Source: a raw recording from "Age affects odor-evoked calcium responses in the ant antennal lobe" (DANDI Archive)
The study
The authors image odour-evoked calcium signals in the antennal lobe of living clonal raider ants (Ooceraea biroi) and ask whether odour coding differs between young, nurse-like workers (about two weeks old) and older, forager-like workers (about two months old). Ants received five general odorants, two alarm pheromones or paraffin oil solvent; odours were at 3% or 48%.

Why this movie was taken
It is one trial of many, not chosen for what it shows: a 15-day-old worker given 3% ethanol, a general odorant, triggered from 2.4 to 7.4 s. GCaMP6s in Orco-positive olfactory sensory neurons reports calcium in their axons in the glomeruli. Right antennal lobe, two-photon; up is lateral, right anterior, though the picture may be rotated or mirrored. Top row: mean of 4 planes 25-70 µm deep; bottom: 4 planes 85-130 µm deep, with separate contrast. Left: fluorescence; right: dF/F against the first 3 volumes (dark grey none, brighter a rise, black -25% or below). 40 volumes, 1.21 s apart, 0 to 47.18 s; 0.385 µm per pixel. Only 8 of 33 planes are used, so some glomeruli are missed. Planes are aligned in x and y only; depth motion can cause flicker or lobe-wide mottling, and bleaching slow dimming.

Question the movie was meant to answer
Does calcium in the glomeruli change around the ethanol stimulus, and if so where, when and in which direction?

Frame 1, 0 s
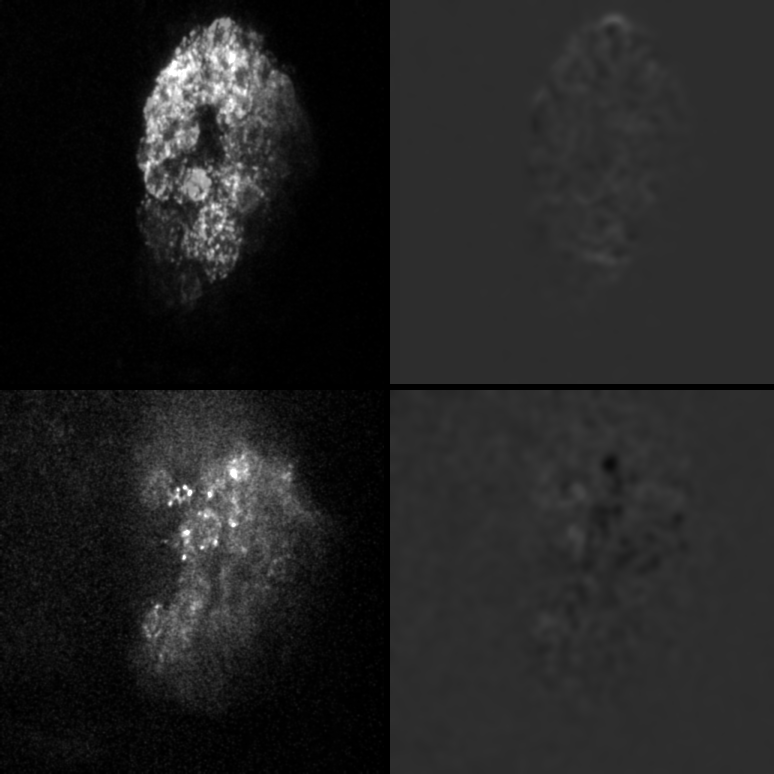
Olfactory sensory neurons in the antenna send axons into this antennal lobe, where they end in glomeruli, compact knots in which they contact projection neurons and local interneurons. In insects generally, neurons sharing an odorant receptor converge on the same glomerulus, so an odour is encoded by which glomeruli are active; clonal raider ants have about 500. Odorant receptors work with Orco as cation channels. Odour binding depolarises the neuron, and spikes reaching its terminals open calcium channels, which GCaMP6s reports. Ethanol at 3% will test which terminals, if any, respond to a weak general stimulus.

No odour has been triggered yet, and the lobe is at rest. Labelled terminals fill packed, rounded glomeruli in the shallow planes around an unlabelled gap, probably core neuropil holding other neurons' processes. Deeper, fewer glomeruli stand out, some outlined by bright puncta that are probably axon swellings. This brightness combines sensor amount, axon density and resting calcium, so a bright glomerulus is not necessarily active.

The dF/F is nearly flat. A small dark spot beside a bright deep glomerulus means only that it is dimmer here than in the three-volume baseline; slight tissue movement could explain it, as could a brief calcium fluctuation. Thin rims at the shallow lobe's edges favour movement.

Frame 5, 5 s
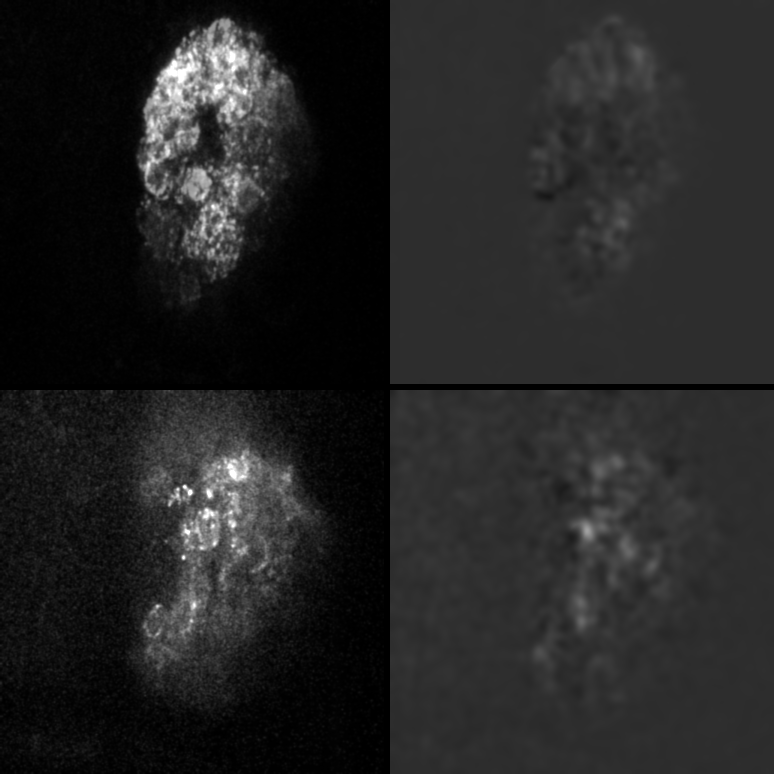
About 2.4 s into the ethanol trigger, sensory terminals in the deep glomeruli brighten together, which is what an odour-driven rise in calcium would look like. Up to trigger onset the dF/F only flickers. A faint deep rise at 3.6 s strengthens by 4.8 s in patches through the middle of the lobe and in a strand running medially from them. The deep glomerulus outlined by puncta leads: its posterior core jumps from about 9% to 53% above baseline in one volume, and the rest of it rises by about 14%. Ethanol-driven spikes admitting calcium into terminals would explain this, and curved, axon-like processes that were faint at rest now stand out, as active axons could.

Movement in depth remains the main rival, because new detail appears inside the glomerulus and light and dark patches lie side by side around one posterior shallow glomerulus. Against it, the rise has almost no dark partner in the deep planes, the glomerulus's puncta keep their places, and the neighbouring cluster of very bright puncta is unchanged. In the shallow planes, lateral and medial glomeruli rise only 5 to 9%, and the bright round one does not respond. A true response should decay after the odour ends.

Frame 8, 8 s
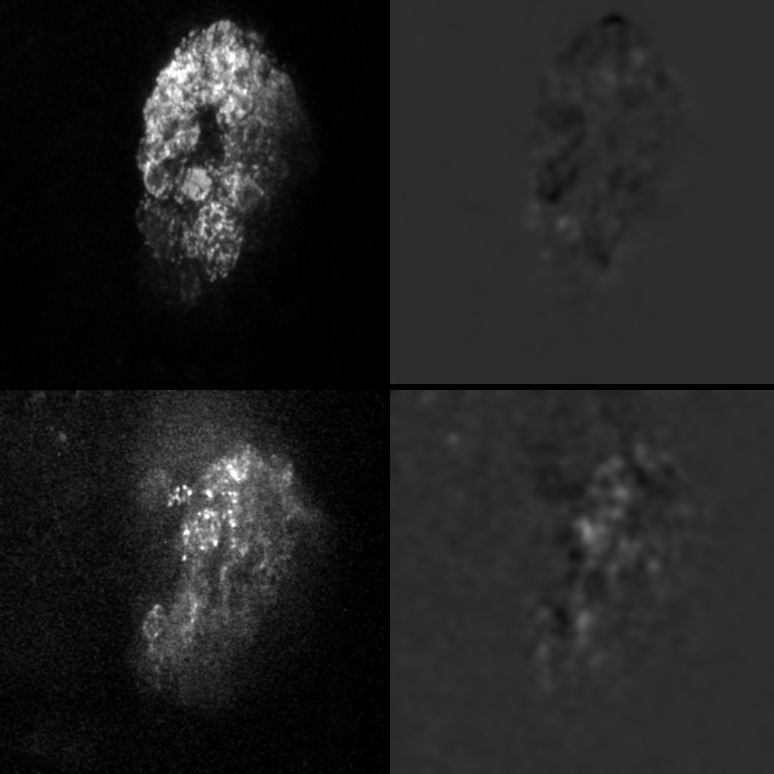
The deep rise holds through the ethanol trigger and starts to fall within a volume of its end, so sensory terminals in these glomeruli may be following the odour. The glomerulus outlined by puncta stays about 24% above baseline at 6 to 7 s, then drops to 17% at 8 s, and the broad rise across the deep lobe fades faster. Its posterior core remains brightest, about 1 s past trigger end, as expected if terminal calcium and GCaMP6s decay over seconds or odour lingers. A displaced lobe could also keep such a core bright, and dark spots now open beside it and beside the medial strand, so displacement is not excluded.

Shallow terminals behave differently. The lobe jolts at 7 s, mottling them and dimming a medial glomerulus, and largely springs back by 8 s, which suits moving tissue better than lower firing or presynaptic inhibition. The bright deep core barely registers that jolt. By 8 s the shallow planes keep only dimming at the lateral tip and around the posterior glomerulus. The bright round glomerulus barely changes, so it shows no detectable ethanol response.

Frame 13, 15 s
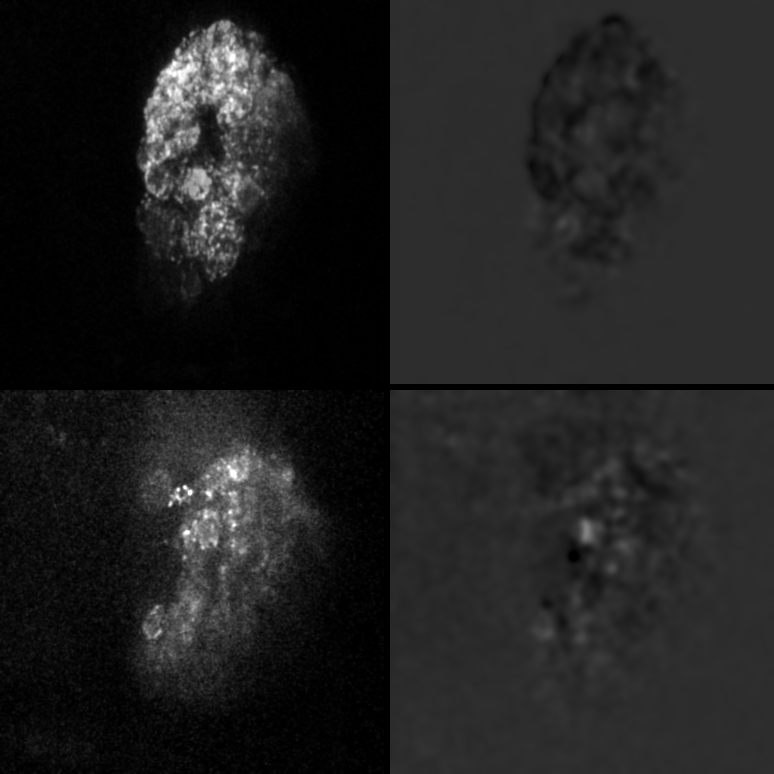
The deep rise decays over the seconds after ethanol, unevenly enough to leave its cause open. The glomerulus outlined by puncta falls from about 15% to 7% above baseline between 10 and 15 s; its anterior half is back at baseline by 12 s, as is the broad rise around it, while its posterior core is still near 40%. Calcium clearing from terminals, with odour lingering near the antenna, could produce a slow decline, but it does not readily explain why one part of a glomerulus outlasts the rest. A punctum on its medial side dims to a black spot by 13 s, and the small ring-shaped deep glomerulus turns dark laterally and bright medially. These pairs point to some depth change or deformation added to, or in place of, a fading response.

Shallow terminals dim by about 5 to 7% across much of the lobe. Lower resting calcium or presynaptic inhibition is possible, but gradual bleaching is likely, and a dark rim along the posterior edge that flickers from 11 s points to movement as well. The bright round glomerulus remains near baseline.

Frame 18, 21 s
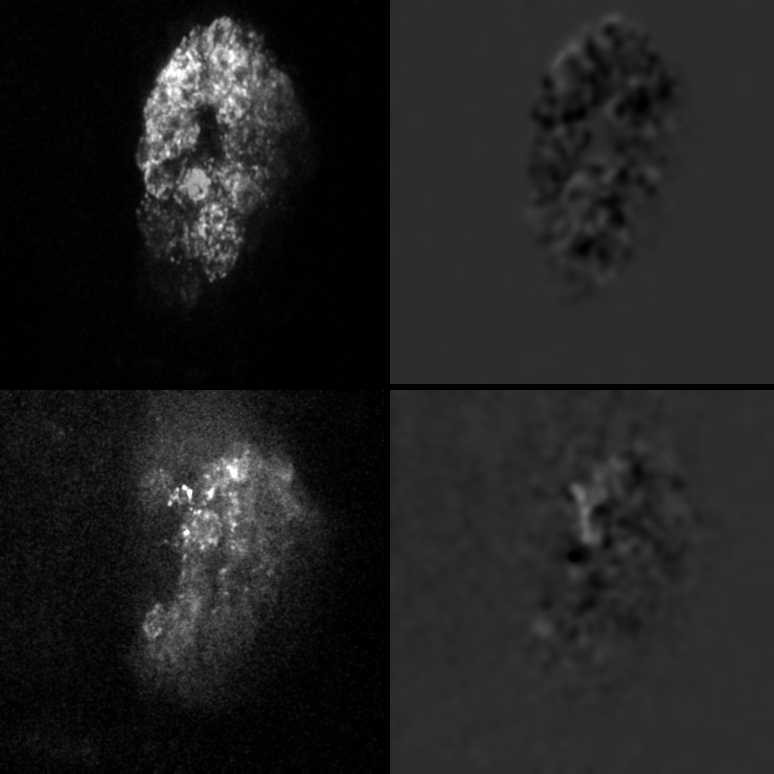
The lobe is jolting 8 to 13 s after the ethanol trigger ended, and these shifts now redraw the deep picture. The posterior core of the punctate glomerulus keeps fading, to about 25% above baseline, but at 19 s a thin streak extends laterally from it beside a longer dark zone, and by 21 s it forks as a row of axon swellings appears at the glomerulus's lateral side. Terminals that stay in their glomeruli could not gain new outlines like this, whereas tissue sliding through the imaged planes could. The core itself changes little as the shallow lobe jumps, so its slow fade follows a different course from the jolts.

Shallow terminals in a medial glomerulus dim sharply at 18 s and partly recover by 19 s. Brief inhibition is conceivable, but such a fast, patchy, late dip is more likely movement. At 18 and 21 s the shallow anatomy resembles the position it visited at 7 s, with a more usual position in between, so the lobe is jumping away and back. Muscle contraction or haemolymph pumping may be moving the brain. The bright round glomerulus shows no sustained change, and no delayed ethanol response is evident.

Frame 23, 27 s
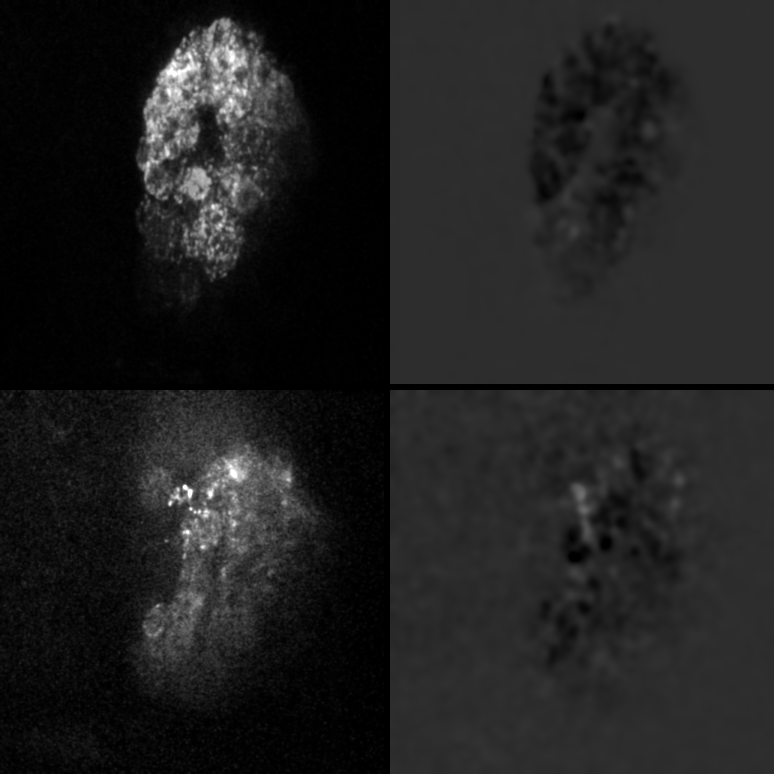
Sensory terminals across the shallow lobe now sit about 10% below baseline, strongest along the posterior edge, with no new odour-like rise nearly 20 s after the ethanol trigger. The decline has been gradual, as bleaching would make it, yet the bright round glomerulus stays within a few per cent of baseline, so a tilt or depth shift probably adds to it. Reduced firing or inhibition cannot be excluded, but the dimming follows the lobe's edge rather than whole glomeruli. A medial glomerulus dims sharply at 25 s and largely recovers by 27 s, repeating its dip at 18 s; recurrence without odour fits jolting tissue.

In the deep planes, the glomerulus outlined by puncta has returned to its baseline brightness as a whole, and its posterior core has faded below 20%. The streak has held a steadier shape since 22 s, while its dark neighbour enlarges and a second dark spot forms on the other side. The row of axon swellings that came into view by 21 s persists where the glomerulus's outline used to be, and the small ring-shaped glomerulus turns partly dark. A lasting change in the depth being sampled explains this better than calcium lingering in terminals.

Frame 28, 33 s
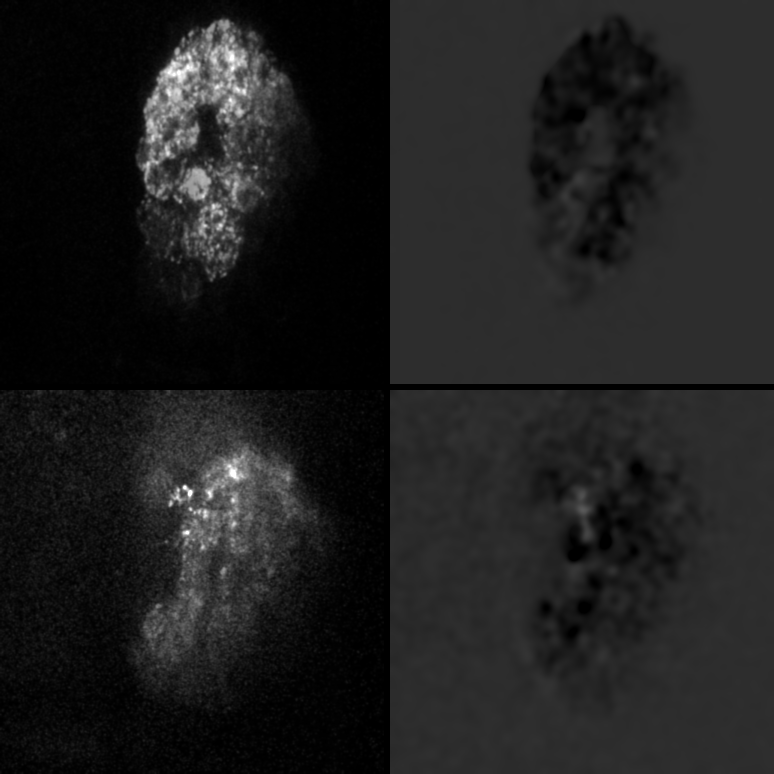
Sensory terminals show no new calcium rise 20 to 25 s after the ethanol trigger ended, and the lobe still alternates between slightly different positions. The shallow medial glomerulus that dipped at 18 and 25 s dims again at 28 s, recovers by 29 s, then dims from 30 s and stays dim through 33 s. At 28 s the posterior edge brightens as the medial glomerulus dims, and the change reverses at 29 s. Slow inhibition could hold the medial glomerulus down, but this off-on-off exchange without odour suits tissue that keeps shifting. The dimming deepens over the lobe's lateral tip as well as its posterior edge, while the bright round glomerulus remains near baseline, so bleaching alone still does not explain it.

In the deep planes, the streak weakens slightly but keeps its place between the same two dark spots. The outline of the small ring-shaped glomerulus weakens by 33 s as dark spots spread over its region, probably because it is partly leaving the imaged depth. Reduced resting calcium could also dim it, but would not readily blur its outline.

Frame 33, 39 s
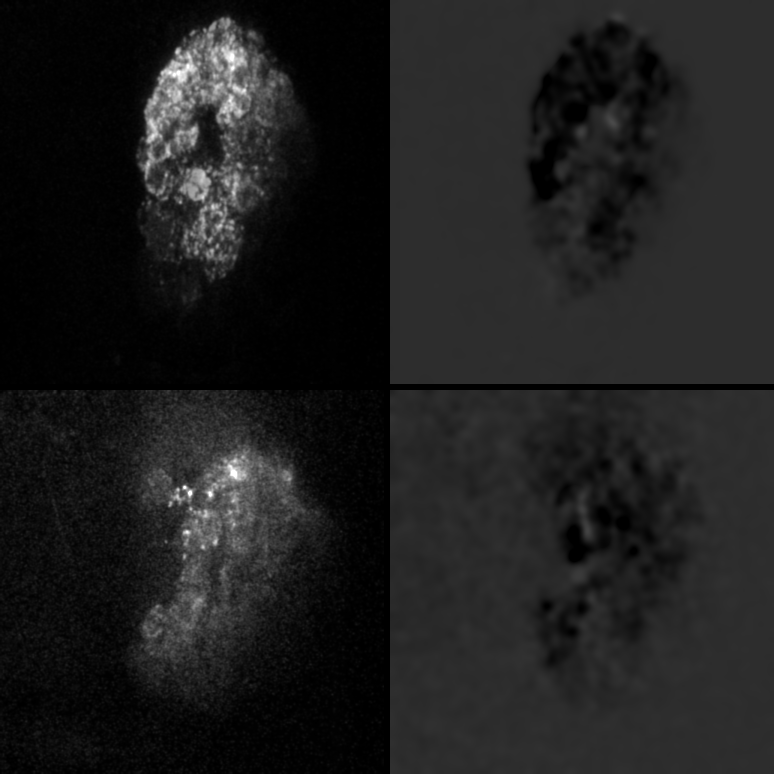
The lobe is still rocking about 30 s after the ethanol trigger, and its sensory terminals show no new odour-like calcium rise. The shallow medial glomerulus darkens further at 35 to 36 s, then partly recovers by 38 to 39 s. As it recovers, dimming deepens along the posterior edge by 39 s, while the lateral part of the lobe stays dim. Inhibition passing from one group of glomeruli to another is conceivable, but a tilting or shifting lobe explains the exchange more simply. The bright round glomerulus stays near baseline.

In the deep planes, the outline of the small ring-shaped glomerulus is clearer again from about 36 s, supporting the idea that it had partly left the imaged depth. It remains partly darker than baseline, so its return is incomplete or some bleaching has accumulated. The bright streak thins and nearly fades by 38 s, then faintly returns at 39 s beside its persistent dark neighbour, again without a link to odour.

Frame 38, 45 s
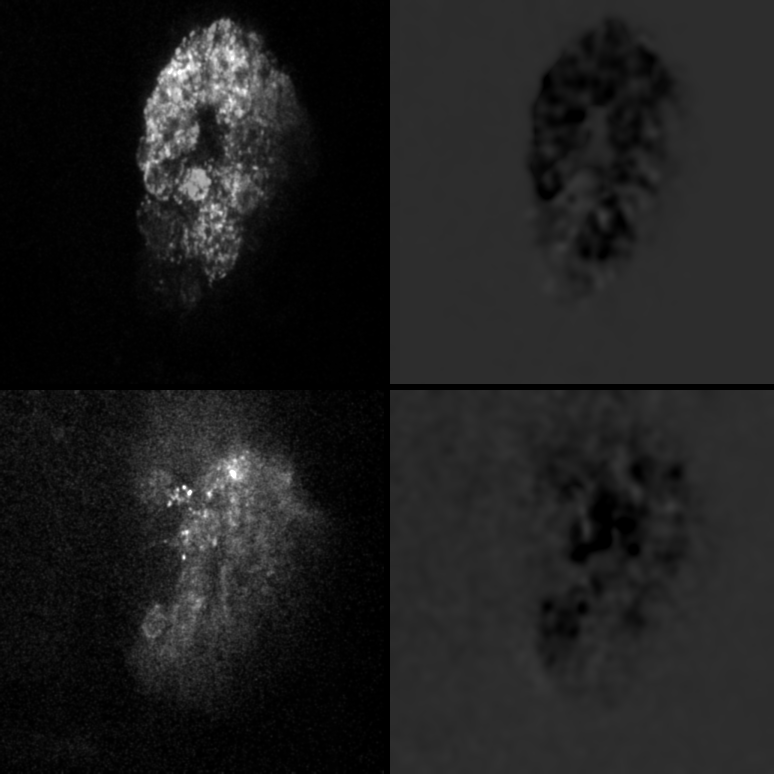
The lobe rocks once more, and its sensory terminals show no odour-like calcium rise almost 38 s after the ethanol trigger ended. The shallow medial glomerulus stays near its recovered level to 42 s, then darkens at 44 to 45 s while dimming along the posterior edge eases slightly. This reverses the exchange seen by 39 s, as expected if the lobe tilts or shifts back and forth; inhibition alternating between these regions without odour is less likely. The bright round glomerulus again shows no sustained change.

In the deep planes, the streak flickers and is faint by 45 s, while dark spots on its anterior side merge. The small ring-shaped glomerulus is clearly outlined yet still below baseline, so bleaching or lower resting calcium may add to a remaining depth mismatch. The glomerulus that brightened during ethanol is now almost 20% below baseline as a whole, so nothing of that early rise persists and no later response has replaced it.

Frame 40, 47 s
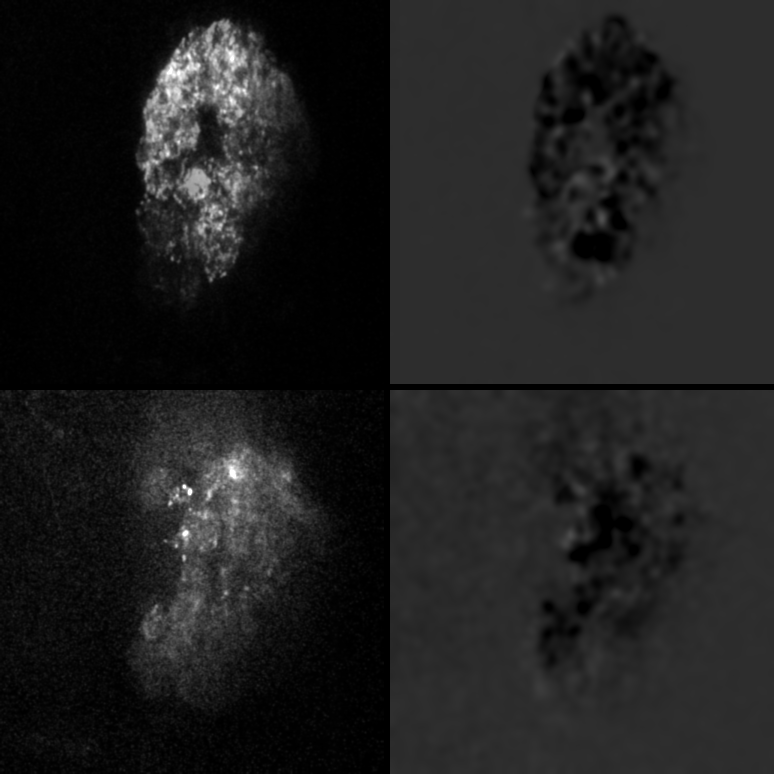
The lobe ends the trial still moving, with its sensory terminals showing no odour-like calcium rise about 40 s after ethanol. The shallow lobe is no dimmer overall from 45 to 47 s, but its mottling sharpens: the medial glomerulus develops two merged black spots while dimming along the posterior edge eases again. This repeats the earlier exchange between these regions, and the lobe comes back close to the position it visited at 18, 21 and 28 s. Widespread inhibition is therefore unlikely. The outline of a posterior glomerulus blurs and the bright round glomerulus gains only a partial bright rim, both suggesting displacement with some deformation, over slow bleaching.

In the deep planes, the streak briefly strengthens at 46 s and breaks into a small patch at 47 s, while the ring-shaped glomerulus changes outline.

Overall, the only change tied in time to 3% ethanol is the deep rise from 3.6 s, which faded after the odour. It is a possible weak response rather than a proven one, and no odour-linked inhibition appears. Unsampled glomeruli may also have responded; repeated trials against solvent would test both.

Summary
Olfactory sensory neurons carry odour information from the antenna to glomeruli, where spikes open calcium channels in their terminals and GCaMP6s reports the calcium. The lobe was near baseline at 0 s. From 3.6 to 4.8 s, within the ethanol trigger, deep terminals brightened together, with almost no matching dimming. One deep glomerulus outlined by puncta reached about 24% above baseline, its posterior core about 55%; shallow glomeruli rose only weakly, by up to 9%. The rise held to 7 s, began falling at 8 s, and had left most of the deep lobe by 12 s, while the core faded over tens of seconds. Separately, the lobe jolted between similar positions at 7, 18, 21, 28, 35 and 46 to 47 s. In these jolts a shallow medial glomerulus dimmed as the posterior edge brightened, and from 19 s new axon swellings came into view in the deep planes. The outline of the small ring-shaped deep glomerulus weakened by 33 s and was clearer again from 36 s. Fluorescence fell by about 15% over the trial, probably through bleaching plus movement, although falling resting calcium cannot be excluded.

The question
The movie gives a candidate, not a proven, answer. Calcium in deep terminals probably or possibly rose from 3.6 to 8 s, mainly in one glomerulus; the timing, direction and fall after trigger end suit ethanol. Puncta stayed in place, and the core's course did not follow the later jolts. Against it, new detail appeared inside that glomerulus, its core outlasted the rest, and a second 3% ethanol trial in the same ant showed no rise there. Trials in two other ants given 3% ethanol also lacked a comparable sustained rise. For comparison, an alarm pheromone in this same ant raised many deep glomeruli from about 8 s, and 3-hexanone in another ant did so from about 6 s; the rise here began earlier, only about 1 s after trigger. The dimming at 27, 39 and 47 s comes too late to read as odour-evoked inhibition. Unsampled glomeruli may have responded.

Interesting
1. Sensory terminals outline some deep glomeruli, leaving a dimmer centre at rest. In honeybees, sensory endings lie in the glomerular cortex (PMC5660842), so the core here may hold other neurons' processes. During ethanol the posterior core of one such glomerulus brightened most, which either shows fine terminals there or a slight depth change. Moderately sure of the outline, unsure of the core; co-labelling sensory and projection neurons in fixed lobes would test this.

2. A deep cluster of very bright puncta contrasts with the evenly filled, bright round shallow glomerulus. The puncta could be large axon swellings or sites of high sensor content, suggesting different terminal architecture. Low confidence; high-resolution stacks with a calcium-insensitive label and a synaptic marker would separate these explanations.

3. The shallow lobe repeatedly jumps away from a usual position and back. The first clear jump falls at trigger end, so an airflow effect is possible, but later jumps come without odour, and a second ethanol trial in this ant shifts before its trigger. Muscle contraction or haemolymph pumping are likelier causes, though unproven; filming antennae and body during odour, solvent and no-airflow trials would test it.

